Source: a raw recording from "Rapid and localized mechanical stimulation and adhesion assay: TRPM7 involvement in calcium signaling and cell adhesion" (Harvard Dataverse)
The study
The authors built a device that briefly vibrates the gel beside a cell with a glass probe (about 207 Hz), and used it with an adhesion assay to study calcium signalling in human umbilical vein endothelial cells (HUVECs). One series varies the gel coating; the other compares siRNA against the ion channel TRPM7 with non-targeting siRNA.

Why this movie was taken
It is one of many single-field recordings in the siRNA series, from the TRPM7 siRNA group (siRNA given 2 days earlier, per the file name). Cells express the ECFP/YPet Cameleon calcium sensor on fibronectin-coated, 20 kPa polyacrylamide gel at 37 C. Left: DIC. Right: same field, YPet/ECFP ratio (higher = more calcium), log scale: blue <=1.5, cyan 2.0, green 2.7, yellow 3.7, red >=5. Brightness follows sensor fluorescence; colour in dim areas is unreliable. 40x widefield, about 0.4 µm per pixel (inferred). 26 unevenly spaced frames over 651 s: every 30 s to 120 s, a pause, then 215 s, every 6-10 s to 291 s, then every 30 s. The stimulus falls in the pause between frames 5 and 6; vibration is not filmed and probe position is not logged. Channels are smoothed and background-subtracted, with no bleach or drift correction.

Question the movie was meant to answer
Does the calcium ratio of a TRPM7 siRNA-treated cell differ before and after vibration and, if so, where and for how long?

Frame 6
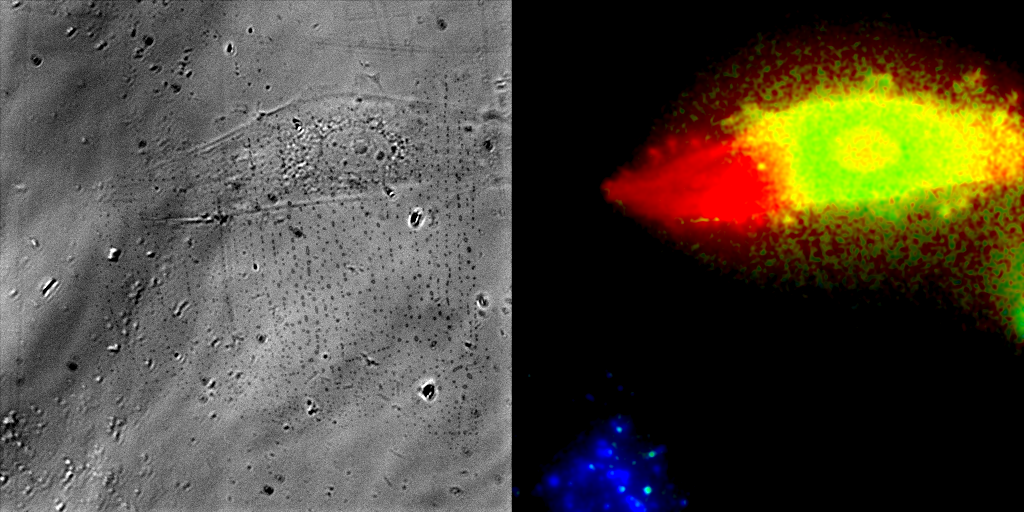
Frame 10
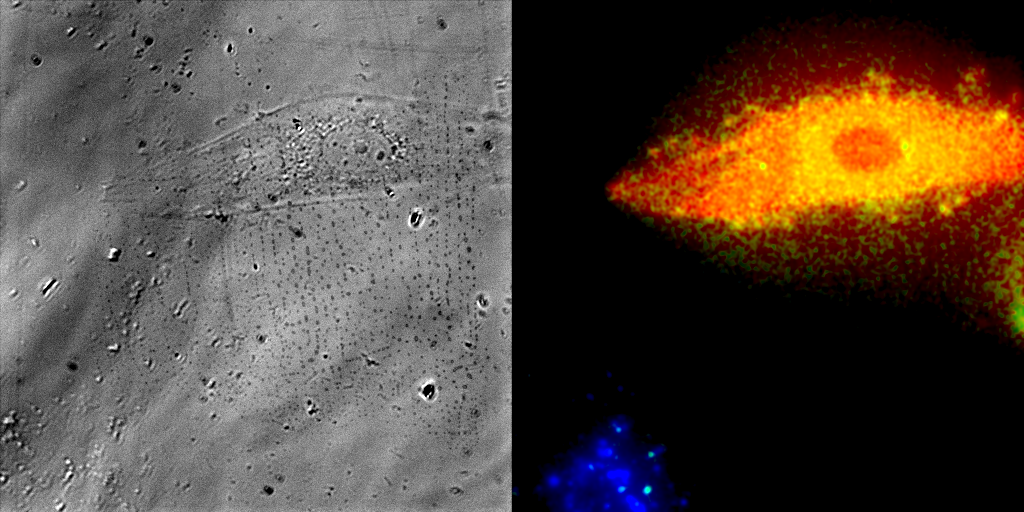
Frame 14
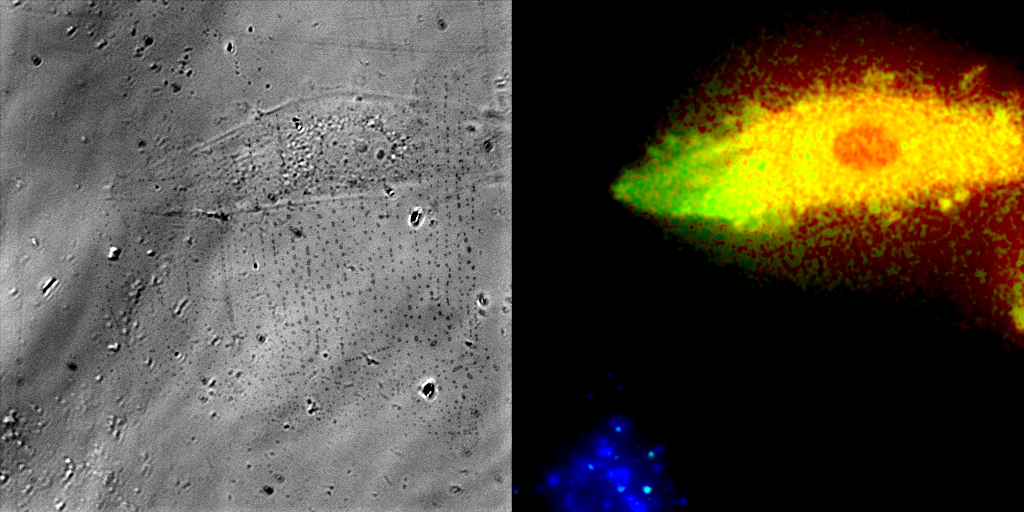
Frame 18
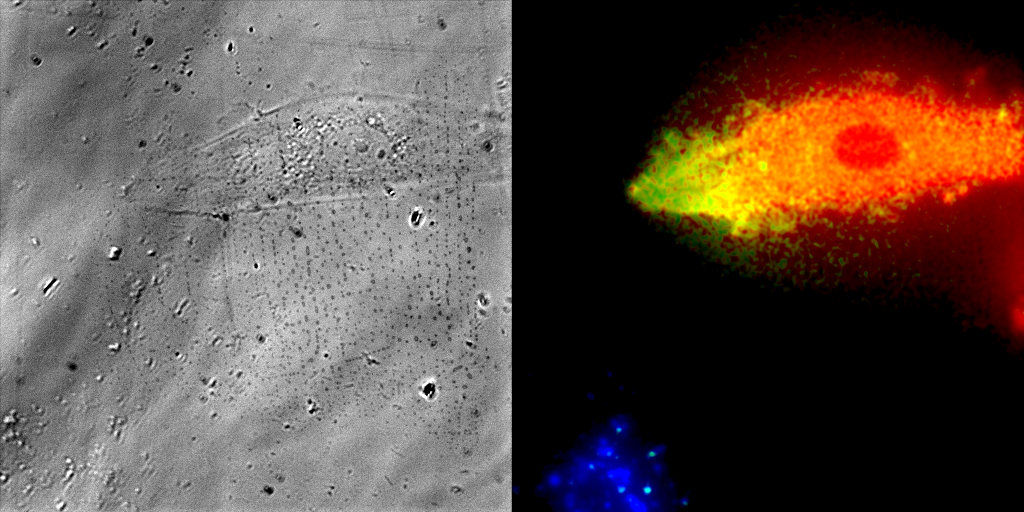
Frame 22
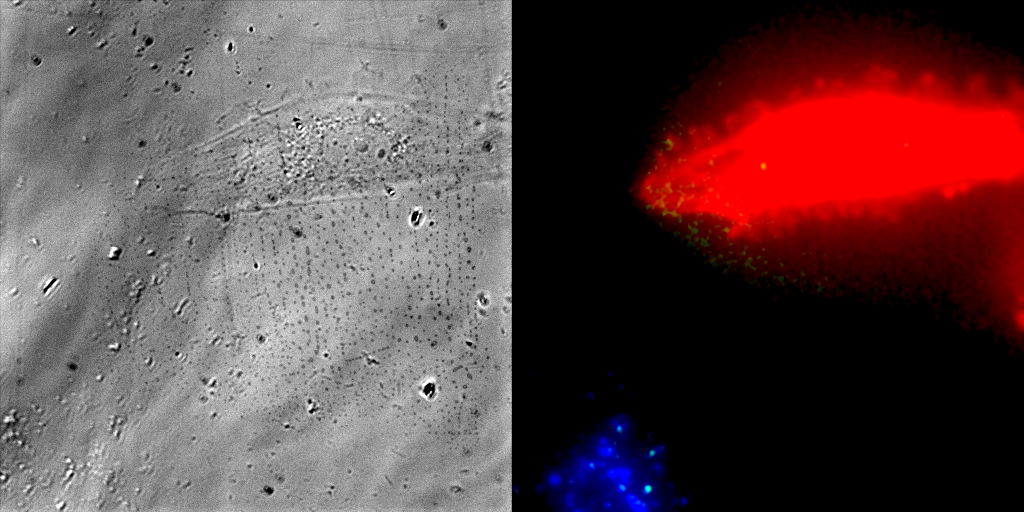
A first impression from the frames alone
A possible neighbour becomes high just before the second calcium rise starts at the adjoining end. The edge strip reads well below the ceiling in frame 14 but at least 5 in frame 15, when the main cell is near its low. The far end, then the body, then the fan rise over the next frames. The strip also looks brighter by frame 18. The inferred possibility is that the second rise is passed in from a neighbour through gap junctions or ATP, as is known in endothelium, and is not a second phase of this cell's own response. If so, a single-cell readout would mix direct and relayed responses.

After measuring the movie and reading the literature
Relay from neighbour not shown by edge strip
In this one cell a second calcium rise begins slightly earlier at the right, off-screen end, but most of the rise comes up everywhere at about the same time and the neighbouring strip was climbing steadily rather than jumping just before, so relay from a neighbour is not shown.

Tests needed for relay that could not be run come first: raw channels, a wider field, gap-junction or ATP blockers, and another movie with a labelled pair. Of the tests that could be run, two came out against relay or a wave.

The vibrated cell first responds at its left fan and later shows a second, lasting rise. The first reader suggested that a neighbour, seen as a strip at the right edge, went high just before and passed the rise in.

The strip is real signal, but it did not go high suddenly. Its foot climbs from 2.99 at frame 6 to 3.91 at frame 14 and 4.33 at frame 15, as a straight line from the earlier frames predicts. Frame spacing lengthens from 10 to 30 s there and the low strip reaches the colour ceiling, which turns a steady climb into an apparent jump. Part of the climb may itself be ratio inflation in dim areas.

In the main cell the early part of the second rise does run right to left: 9 of 11 adjacent columns are in order at 0.2 above trough, 347 s to 377 s, and this holds from 0.05 to 0.4. The bulk does not: 0.7 above trough is reached at 416-426 s everywhere with no order, and a common onset is preferred by AICc. I therefore withdraw a travelling wave.

The processed, clipped video could have produced the small lead. A mixing calculation shows that 30-40% strip light over a common rise gives nearly the observed time at the right end, and lower edge bands lead in two columns. Against stray light, full-brightness rows show no consistent gradient toward the strip. Leftover decay of the first rise, stronger on the left, could also delay the apparent start there. Before the stimulus the right end already drifted up more (0.80 against 0.19 at the left), so the right end was different from the outset.

One isolated non-targeting cell, of five other movies, shows a second rise with one end leading. A visible neighbour is therefore not required, though that cell recovered and this one did not.

Seen: one cell, second rise, small right-end lead. Untested: cause, strip identity, any role of TRPM7. The paper measures one region near the probe, and I found neither second rises nor neighbours in the text read. The nearest opened paper, PMC3531288, already shows calcium passing between mechanically stimulated HUVECs. I put an own late response at about 60% and relay at about 20%; the rest is undecided.

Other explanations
1. Relay from a neighbour by gap junctions or ATP (about 20%). For: early part leads at the end beside the strip; the strip lacks the main cell's peak and trough. Against: no strip event at the onset; low strip was already about 4.2 while the far end fell from 4.49 to 3.94; bulk of the rise is simultaneous; isolated cell also rises twice. Untested: blockers, wider field.

2. Strip jump made by display ceiling plus longer frame spacing (about 90% for the jump). For: linear forecast. Against: low-strip value is clipped.

3. Out-of-focus strip light or dim-area drift producing the small right-end lead (about 35% as a main cause of the lead). For: in a mixing calculation, a common cell rise plus 30-40% strip light gives about 346-357 s at the right end, close to observed; brightness just below the right end is about 115-129 on a display where the cell is clipped at 255, so such a share is not excluded there; lower edge bands lead in two columns (349 against 361 s in x403-430; 356 against 367 s in x376-403, where the top edge band is equally early). Against: full-brightness rows 123-177 show no consistent gradient toward the strip; mid-cell columns would need shares near 20%.

4. Leftover decay of the first, left-sided rise delaying the apparent start on the left (about 35%, can combine with 3). For: common-onset model preferred by AICc. Against: columns with similar decay in frames 13-14 (x430 and x310) still differ.

5. Strip is a lobe of the same cell (about 35%). For: continuous fluorescence, no DIC boundary. Against: different time course.

6. Ratio inflation in dim areas explains the strip's climb (about 30%). For: matched halo climbs and some halo rises at frame 15 while adjacent cell falls; dim areas stay at the ceiling after recovery in NONTARG-D2-C1. Against: flat dim areas in two other movies; debris here 1.72-1.96.

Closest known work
PMC3531288 is the nearest paper that I opened (passages). Same: HUVECs, mechanical stimulation, calcium passing between cells, treated as gap-junctional; a second rise where two waves meet. Different: patterned chains with all cells in view, 1.2 s sampling, about 17 um/s; a return hump in the stimulated cell is called a model artefact not seen in experiment. What would be new here is a returned rise in the stimulated cell, and this movie does not show that.

PMC3203865 (abstract; keyword passages): the earlier device, same cells and sensor, whole-cell rises; my keyword search found no relay or second rise.

PMC4422584, the source (opened): same data; does not discuss either.

PMC13738708 (abstract only, a check, not opened): endothelial laser injury, wavefront spreading outward, carbenoxolone-sensitive first neighbours.

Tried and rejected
Rejected or weakened readings:
- Strip jump at frame 15 as an event: linear forecast.
- My own first reading, a leftward wave of about 3 um/s: order disappears at 0.7 and 0.9 above trough and AICc prefers a common onset. The earlier summed-error comparison was not penalised for extra parameters.
- My earlier rejection of stray light: too strong; 30-40% strip light could mimic the right-end lead.
- Stage drift: at most about 0.75 px relative to frame 14.
- Global ratio rescaling: debris dots stay at 1.72-1.96.
- Strip mid-section timing: at the ceiling too early.

Tests needed that could not be run: raw ECFP/YPet, wider field, gap-junction or ATP blockers, and a labelled-pair replicate.

